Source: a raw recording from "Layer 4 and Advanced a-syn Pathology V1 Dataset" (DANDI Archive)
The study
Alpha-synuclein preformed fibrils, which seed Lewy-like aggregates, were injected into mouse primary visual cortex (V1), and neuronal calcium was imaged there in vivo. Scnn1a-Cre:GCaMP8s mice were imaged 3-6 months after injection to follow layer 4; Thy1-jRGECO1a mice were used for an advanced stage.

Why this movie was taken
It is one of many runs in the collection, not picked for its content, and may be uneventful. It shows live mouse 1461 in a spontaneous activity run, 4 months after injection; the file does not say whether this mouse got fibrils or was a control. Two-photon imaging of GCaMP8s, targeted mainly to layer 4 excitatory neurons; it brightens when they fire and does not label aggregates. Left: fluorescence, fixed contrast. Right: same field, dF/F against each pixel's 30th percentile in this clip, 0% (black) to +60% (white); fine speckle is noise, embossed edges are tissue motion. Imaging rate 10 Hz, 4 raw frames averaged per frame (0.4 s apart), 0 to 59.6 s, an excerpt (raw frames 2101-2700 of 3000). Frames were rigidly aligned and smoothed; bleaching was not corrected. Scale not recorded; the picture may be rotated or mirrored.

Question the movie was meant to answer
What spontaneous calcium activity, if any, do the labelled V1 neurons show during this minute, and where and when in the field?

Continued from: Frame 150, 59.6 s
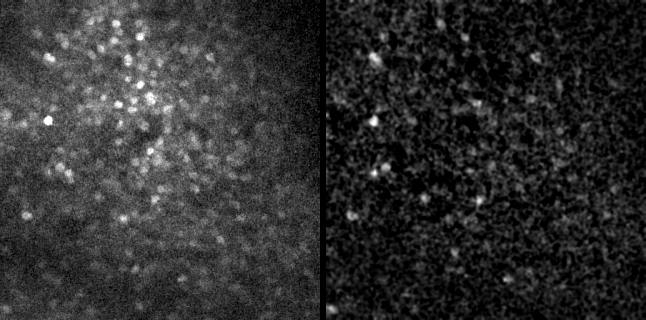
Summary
Layer 4 excitatory neurons take thalamic input, amplify it through recurrent excitation held in check by inhibition, and send it mainly to layer 2/3. Here, with no stimulus, they fired sparsely: a few cells were active at a time while most stayed near baseline. GCaMP8s reported bursts lasting about a second and episodes lasting several; some lower-edge cells stayed moderately raised for up to 20 s.

At 0 s only a few somata stood out. From 5.6 to 11.6 s strong firing was concentrated in a few widely separated cells, including one at the top of the dense patch. Weaker, longer activity then built toward the edges, and margin cells fired at 19 to 22 s and again at 26.8 to 32 s. Recruitment was broadest at about 31 to 37 s, thinned to a lull at 43 to 46 s, and resumed in outer and upper-end cells. At 54 to 57 s several of the cells of 5.6 to 10 s fired again. By 59.6 s side and lower-margin cells led. Diffuse fluctuations changed somata and background by nearly the same fraction, so they probably reflect imaging brightness rather than neuropil calcium.

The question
The movie answers this partly. It clearly shows spontaneous calcium transients in individual neurons throughout the minute, both in the dense patch and in the sparse outer field. At 9.2 s, somata at the top of the patch, beside it and far from it are bright. Other sets are active at 26.8, 38.4 and 59.6 s. Three different neurons at the top of the patch take part, at about 7 to 15, 23 to 35 and 38.8 to 40 s, and the first returns at 54.4 s. Neighbours sometimes rise close together, but no volley recruits the whole field.

Exact spike times, faint cells and neuropil activity remain unresolved, because of 0.4 s averaging, noise, changing brightness and possible focus change. The movie cannot address alpha-synuclein effects without knowing the treatment.

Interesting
1. A subset of cells returns when the tissue shifts. The field is slightly displaced at about 4.8 to 9.2, 37 to 42 and from 54.4 s, and 11 of the 67 most active somata follow those periods, against at most 5 when the timing is shifted. The mouse may have moved: running raises firing in V1 layer 4 [PMC5030095]. Yet movement can also shift the focal plane and change brightness without firing [PMC7318612]; confidence in the coincidence is moderate, in its cause low. Record running and pupil, add a static structural marker, and image several planes.

2. The very bright side cell is still bright in raw fluorescence at 38.4 s, when its dF/F is weak. It may fire so often that its baseline is raised, or simply express more sensor; confidence is moderate. Recompute its baseline over all 3000 raw frames, and test with cell-attached recording.

3. Neighbouring neurons sometimes take turns, as beside the patch from 9.2 to 11.6 s. Local inhibition or separate inputs could cause this, but the tissue slipped back at about 9.6 s, so a focal change could too; confidence is low. Compare pairwise correlations with time-shuffled traces in still periods, then silence interneurons optogenetically.

